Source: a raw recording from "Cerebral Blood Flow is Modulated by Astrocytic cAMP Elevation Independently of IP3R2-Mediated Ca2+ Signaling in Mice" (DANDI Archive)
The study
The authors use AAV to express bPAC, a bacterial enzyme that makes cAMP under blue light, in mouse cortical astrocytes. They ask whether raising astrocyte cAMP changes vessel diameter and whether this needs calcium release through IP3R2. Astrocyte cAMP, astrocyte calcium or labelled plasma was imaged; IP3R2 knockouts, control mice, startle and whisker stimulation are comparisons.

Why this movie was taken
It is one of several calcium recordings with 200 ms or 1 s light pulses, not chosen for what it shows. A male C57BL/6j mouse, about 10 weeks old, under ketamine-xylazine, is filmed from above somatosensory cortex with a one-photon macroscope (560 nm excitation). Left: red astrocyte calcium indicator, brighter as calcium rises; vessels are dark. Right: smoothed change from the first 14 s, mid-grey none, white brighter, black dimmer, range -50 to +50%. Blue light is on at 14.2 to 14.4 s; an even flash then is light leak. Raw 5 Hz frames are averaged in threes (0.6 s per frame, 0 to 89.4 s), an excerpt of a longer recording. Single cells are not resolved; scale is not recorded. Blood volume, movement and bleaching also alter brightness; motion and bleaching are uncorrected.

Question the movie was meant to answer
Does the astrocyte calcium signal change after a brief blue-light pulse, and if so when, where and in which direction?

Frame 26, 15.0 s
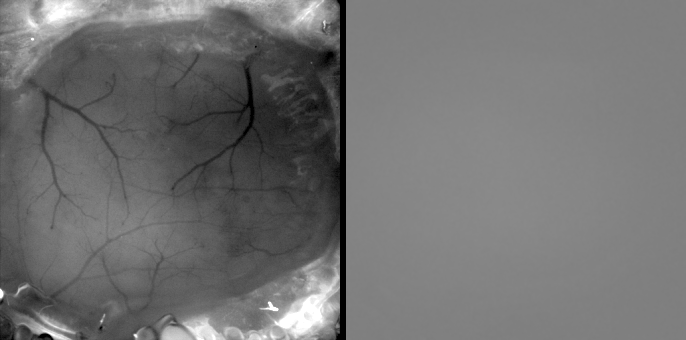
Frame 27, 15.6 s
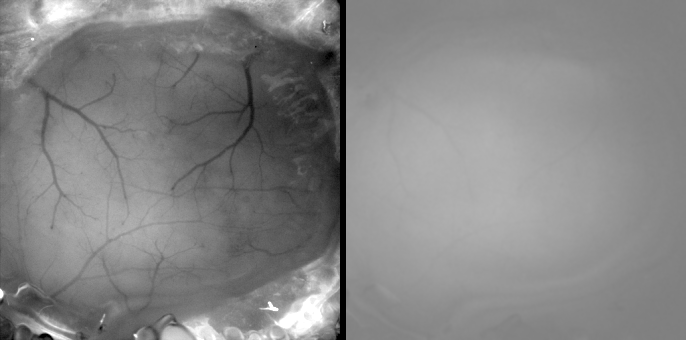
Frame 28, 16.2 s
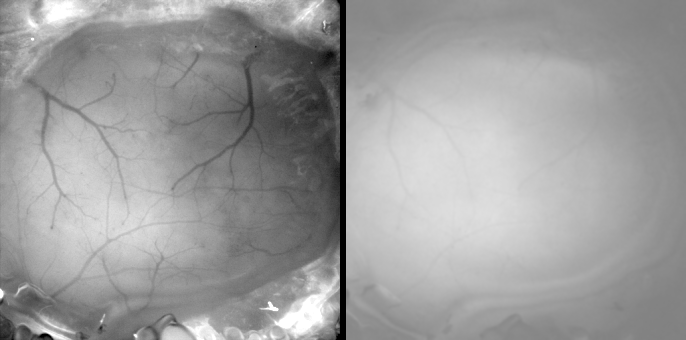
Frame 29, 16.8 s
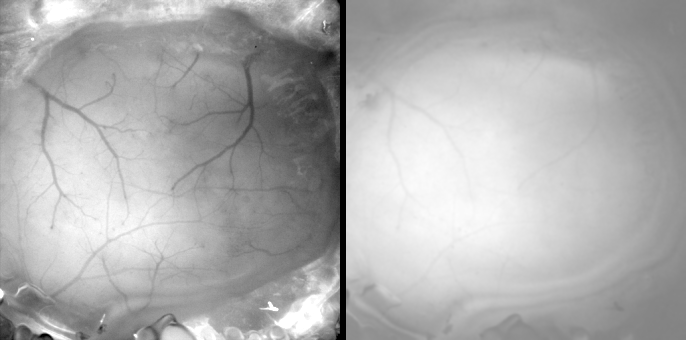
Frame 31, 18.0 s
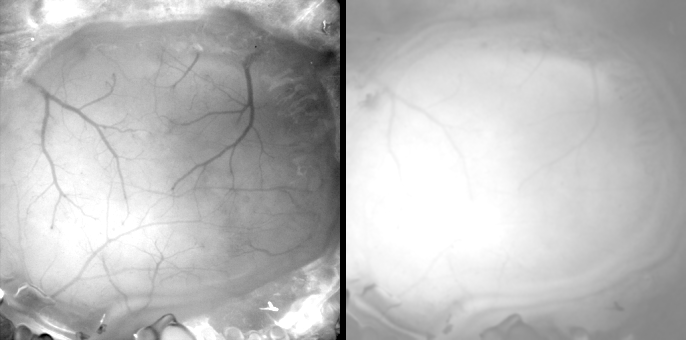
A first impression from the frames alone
A 200 ms cAMP-raising pulse is followed within about a second by a large, tissue-wide astrocyte calcium rise despite ketamine-xylazine. Frames: after the leak flash, a cortex-centred gain of about 3% remains at 15.0 s and grows in darkness to about 42% in central and at least 52% in left-central cortex by 18 s. Established: cAMP does not by itself open IP3 receptors, and xylazine should lower the noradrenaline-driven IP3 supply, so a fast, steep and near-synchronous rise is not an obvious outcome. Inference: resting IP3 may be enough once PKA sensitises the receptors, or cAMP may make IP3 through Epac and phospholipase C, or act indirectly through neurons or released transmitters. The notes say the other recordings examined show a similar rise.

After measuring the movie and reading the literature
CAMP light pulse precedes cortex-wide astrocyte indicator rise
A fifth of a second of blue light, meant to make the messenger cAMP in the brain's astrocytes, is followed about a second later by a large brightening of a calcium indicator across the exposed cortex of anaesthetised mice, but no light-only control was available to prove that cAMP is the cause.

No movie without bPAC, and no knockout, was available, so what follows shows a light-locked indicator rise and not its cause.

After the pulse meant to make cAMP in cortical astrocytes, the red calcium indicator brightens across the exposed cortex. The leak flash lifts everything by a few percent in frame 25. One frame later off-cortex areas are back at baseline and central cortex stays about 3% up. Over the next 3 s, with blue light off, it grows to about 37% centrally, at least 52% left-centrally, where the display clips, and 24% on the right. Extrapolated onset is 0.7-0.9 s after the pulse, half-rise 16.2 s, peak 18.8 s and half-decay 4.8 s. Averaging blurs timing by up to 0.6 s, and scatter and smoothing exaggerate uniformity, but neither can create a rise lasting seconds.

It appears in 6 of 6 movies, from four mice by vessel matching. In mouse Ca3, on identical unclipped pixels, 1 s of light gives 44.6% and 200 ms gives 28.3%.

Is it calcium? R-GECO1, a red indicator, is photoactivated by blue light and decays with half-lives of 0.56-0.94 s. Assigning all of frame 26 to such decay still leaves 94-99.7% of the peak in every movie. It may, however, account for the first 3%. Movement was at most 0.05 px, by a test that recovers imposed shifts. In a related study, blue light without a working actuator did not raise astrocyte calcium. A real calcium rise is about 85% likely, bPAC dependence about 75%.

Against a tidy account: latency follows light brightness in only four of six movies; off-cortex areas rise by 3-11%, probably scatter; leak still contaminates frame 26 of the 1 s movies, so my earlier onset times for the other movies are withdrawn; and a longer pulse would also enlarge a direct light effect.

Mechanism is untested: PKA, Epac, neurons or transmitters all fit. 'Despite ketamine-xylazine' means only that it occurs under it.

The source, PMC12260423, could not be opened. Its title and these dedicated calcium sessions make it very probable that it reports this response. The nearest work I opened, PMC10083367, reviews Gs-DREADD-evoked astrocyte calcium in hippocampus, suspected Gq spill-over; beta-receptor cAMP in olfactory-bulb astrocytes gives none. What is left is a receptor-free cyclase in cortex, which is this experiment's intended readout. I rate it a new case of a known kind, probably already in the source.

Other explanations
1. Photoactivation of a red GECO-type indicator: R-GECO1 does this, with half-lives of 0.56-0.94 s (PMC3586699). Tested: it should be largest at the pulse and fall, but the signal grows; assigning all of frame 26 to it leaves onset at 15.1-15.4 s and 94-99.7% of the peak. As main cause about 4%; as part of the 15.0 s residual, quite possible. A photoproduct that builds up slowly in the dark is not covered by this test. 2. Direct blue-light or heat effect, or a retinal/startle response, driving real calcium without bPAC: not testable here; about 12%. PMC8019746's no-retinal controls and anaesthesia argue against; control mice in PMC10487464 did dilate vessels when awake, and its authors could not exclude a direct blue-light effect. 3. Blood volume, movement or pH: movement tested and not found; dilation would normally darken tissue; pH not testable. As main cause about 5%. 4. Lasting leak or display artefact: off-cortex is back to baseline at frame 26 in the main movie; under 1%. Leak does contaminate frame 26 of the 1 s movies. 5. Indirect calcium rise via neurons or transmitters after cAMP: compatible, perhaps 30% within the favoured account.

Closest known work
Nearest paper opened: PMC10083367 (review): Gs-DREADD, a cAMP-raising receptor, evokes calcium rises in hippocampal astrocytes (Chai 2017, Nagai 2021, cited there, not opened), but another Gs receptor, Rs1, did not; the authors suspect spill-over to Gq. Same direction; differs in tool, region and time scale. Left as possibly new: a cyclase with no receptor, in cortex in vivo, with the indicator rising within about a second; but the source very probably has this already. Source, PMC12260423: not opened (unavailable). PMC8019746 (opened): blue light on Optoα1AR raises astrocyte calcium in cortex, onset to peak about 4.9 s; Gq-driven. PMC10487464 (opened): same Gq tool, vessels unchanged. PMC13355343 (opened): isoprenaline raises cAMP without calcium in olfactory-bulb astrocytes; opposite result by a receptor route. PMC8021869 (opened): noradrenaline calcium signals there do not need beta receptors. PMC6981284 (opened): noradrenaline-evoked calcium was unaffected by propranolol, cAMP by prazosin. PMC12554215 (opened): DdPAC in cortical astrocytes causes LTP without IP3R2 and raises blood flow; no calcium-imaging readout of DdPAC in the passages read. PMC3586699 (opened): R-GECO1 photoactivation. PMC5544736 (opened): bPAC raises cAMP rapidly in HeLa cells. PMC13360413, PMC12516802 and PMC11291286 (opened): nothing closer in the passages read.

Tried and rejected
Leak persistence (main movie off-cortex at baseline in frame 26). Decaying photoactivation as the main signal (worst-case subtraction, 6 of 6 movies). Repeated frames (none). Movement (at most 0.05 px; positive control passed). Blood volume (expected sign wrong). A biological undershoot (matches pre-pulse slope). A slow spreading wave (half-rise times span about 0.3-0.6 s per movie). Latency set by light dose (fails in 2 of 6). My own a check onset times for the five other movies (clamped, withdrawn; replaced by). Ten searches found no open full text of the source.

